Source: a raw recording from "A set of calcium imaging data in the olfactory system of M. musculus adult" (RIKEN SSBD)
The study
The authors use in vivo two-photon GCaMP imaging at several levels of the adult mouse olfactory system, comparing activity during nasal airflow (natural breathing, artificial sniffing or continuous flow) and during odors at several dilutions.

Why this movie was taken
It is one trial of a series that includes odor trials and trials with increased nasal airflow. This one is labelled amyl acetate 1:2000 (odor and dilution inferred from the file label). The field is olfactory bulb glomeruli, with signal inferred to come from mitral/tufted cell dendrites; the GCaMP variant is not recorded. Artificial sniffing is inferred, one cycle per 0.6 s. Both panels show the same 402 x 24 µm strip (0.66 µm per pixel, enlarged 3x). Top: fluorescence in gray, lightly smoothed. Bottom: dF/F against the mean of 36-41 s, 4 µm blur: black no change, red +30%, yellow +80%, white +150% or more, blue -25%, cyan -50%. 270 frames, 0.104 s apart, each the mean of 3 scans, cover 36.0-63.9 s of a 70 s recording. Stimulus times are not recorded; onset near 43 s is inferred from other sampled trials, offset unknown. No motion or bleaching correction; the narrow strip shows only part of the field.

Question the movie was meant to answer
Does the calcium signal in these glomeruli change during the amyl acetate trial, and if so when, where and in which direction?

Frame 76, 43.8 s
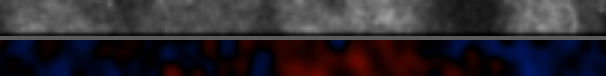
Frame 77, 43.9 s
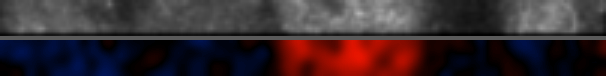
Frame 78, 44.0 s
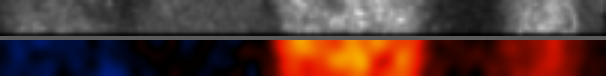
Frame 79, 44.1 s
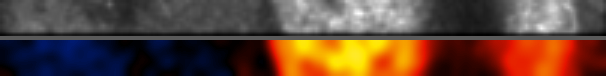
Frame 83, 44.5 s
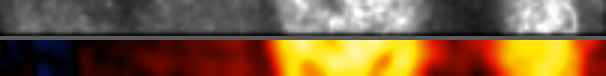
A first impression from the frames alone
One glomerulus changes its sniff phase during the odor while its neighbours keep theirs. From the notes' measurements, the first-excited glomerulus peaks about 0.05 s before the middle territory before the stimulus, about 0.18 s after it during the stimulus, and almost together with it afterward. The brightest glomerulus keeps its phase, and the companion airflow trial shows no shift. Odor input may add a delayed component to the airflow-timed input, because the odor must dissolve and drive slow receptor transduction. The glomerulus would then change from an airflow clock to an odor clock. Feedback inhibition that cuts the early part of each pulse could also delay it. A caution is that the middle territory responds weakly to odor and is not a neutral clock, and the shift is only about two frames.

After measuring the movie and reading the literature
Odor moves one glomerulus's sniff timing, two hold
In one odor trial, one olfactory bulb unit began to peak about 0.22 s later in each 0.6 s sniff cycle and largely went back afterwards, while two of three other measured units kept their timing; odor-driven timing shifts are already described for the bulb.

This is one odor trial in one animal, without a recorded sniff signal, so repeatability, dilution dependence and cause are untested. What can be tested is the timing.

Before odor, the four measured glomerular territories already pulse with the artificial sniff, each at its own moment in the 0.6 s cycle. During odor, the first-excited glomerulus peaks 0.221 s later (95% interval 0.193 to 0.245), about a third of a cycle. The middle territory moves by -0.003 s and the brightest by +0.006 s. Cycle by cycle, the first-excited glomerulus is late in 15 of 15 stimulus cycles, against 0 of 15 in each of the other two; all 14 of its column strips shift alike. In the airflow trial it is late in 0 of 15 cycles.

Three limits belong beside this. The left territory's rhythm is too weak during odor to say that it holds, and it reads +0.179 s at onset. The return after odor rests on a very small rhythm: the window fit says +0.005 s, but 3 of 11 single cycles are still late. And in the airflow trial the brightest glomerulus shifts by 0.065 s, so airflow too can move phase.

The raw processing does not explain it. Display gamma and further averaging leave about 0.22 s; a wrong clock frequency moves all territories together and leaves the gap between them. A transplanted odor envelope makes only 0.014 s. High calcium alone is unlikely, because the brightest glomerulus rises as much without moving.

The likely explanation is that odor drives this glomerulus with a lag different from its airflow response. Whether odor adds to the airflow pulse or replaces it is undecided. A simple sum misses the late phase by 0.046 s when calibrated at onset, but by only 0.022 s when calibrated later, and the odor phase itself drifts. Sensory transduction and bulb inhibition cannot be separated here, and a delay of 0.22 s looks the same as an advance of 0.38 s.

The finding is probably ordinary for this study. The nearest paper I opened, PMC7378796, reports that odor moves the sniff phase of putative mitral cells, by an advance of about 60 ms, while putative tufted cells hold. The probable source, Iwata et al. 2017, has odor phase coding in its title, but I could not open it and the link is an inference. What is left is the size and later direction in one glomerulus, which that paper may already show.

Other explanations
1. Decay or envelope artefact: C's airflow-trial rhythm on the odor envelope shifts +0.014 s; detrend orders 4-16 agree. Under 2%.
2. Reference moves or clock slips: M and B hold together, 0 of 15 cycles each. Under 2%.
3. Airflow change from valve switching: would be expected to affect M and B too; the airflow trial moves B, not C. About 3%.
4. Indicator nonlinearity at high calcium: B rises as much without shifting, and C stays shifted at a mean of only +14%. Not modelled directly. About 3%.
5. Inhibition cutting the early part of the pulse, as the main cause: compatible, not separable here. About 15%.
6. Scatter from a neighbour: 14 of 14 columns of C shift alike. Under 2%.
7. Display, averaging or excerpting: leaving gamma uninverted gives 0.221 s, a further 3-frame average 0.223 s. Each frame averages 3 scans, the same for all territories, which can blunt amplitude but not move one territory alone. Under 2%.

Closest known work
Nearest opened: PMC7378796. Same: odor moves the sniff phase of putative mitral cells from their no-odor baseline (269 to 207 ms), while putative tufted cells keep theirs. Differs: an advance of about 60 ms in spikes, against a later calcium peak by 220 ms in one glomerulus. Left as new: only the size and later direction in one glomerulus, which the unread source may already show.
Iwata et al. 2017: not opened, probably these data.
PMC6597857 (opened): artificial inhalation and two-photon imaging; diverse odor latencies, but clean-air responses too rare to compare latency.
PMC3027679 (opened): nasal flow rate reshapes rat bulb odor responses; no glomerular phase imaging.
PMC8578712 (opened): the abstract places much timing diversity already in glutamate input; no odor-against-airflow phase test in the passages read.

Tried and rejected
Detrending artefact, reference drift, clock error, duplicated frames (none), clipping (at most about 1% of sampled pixels), gamma, extra averaging and spatial patchiness were tested and do not make the shift. My earlier reading that the sum model fails, favouring replacement, was weakened by a check and is withdrawn as undecided. Ten literature searches did not return the probable source paper.

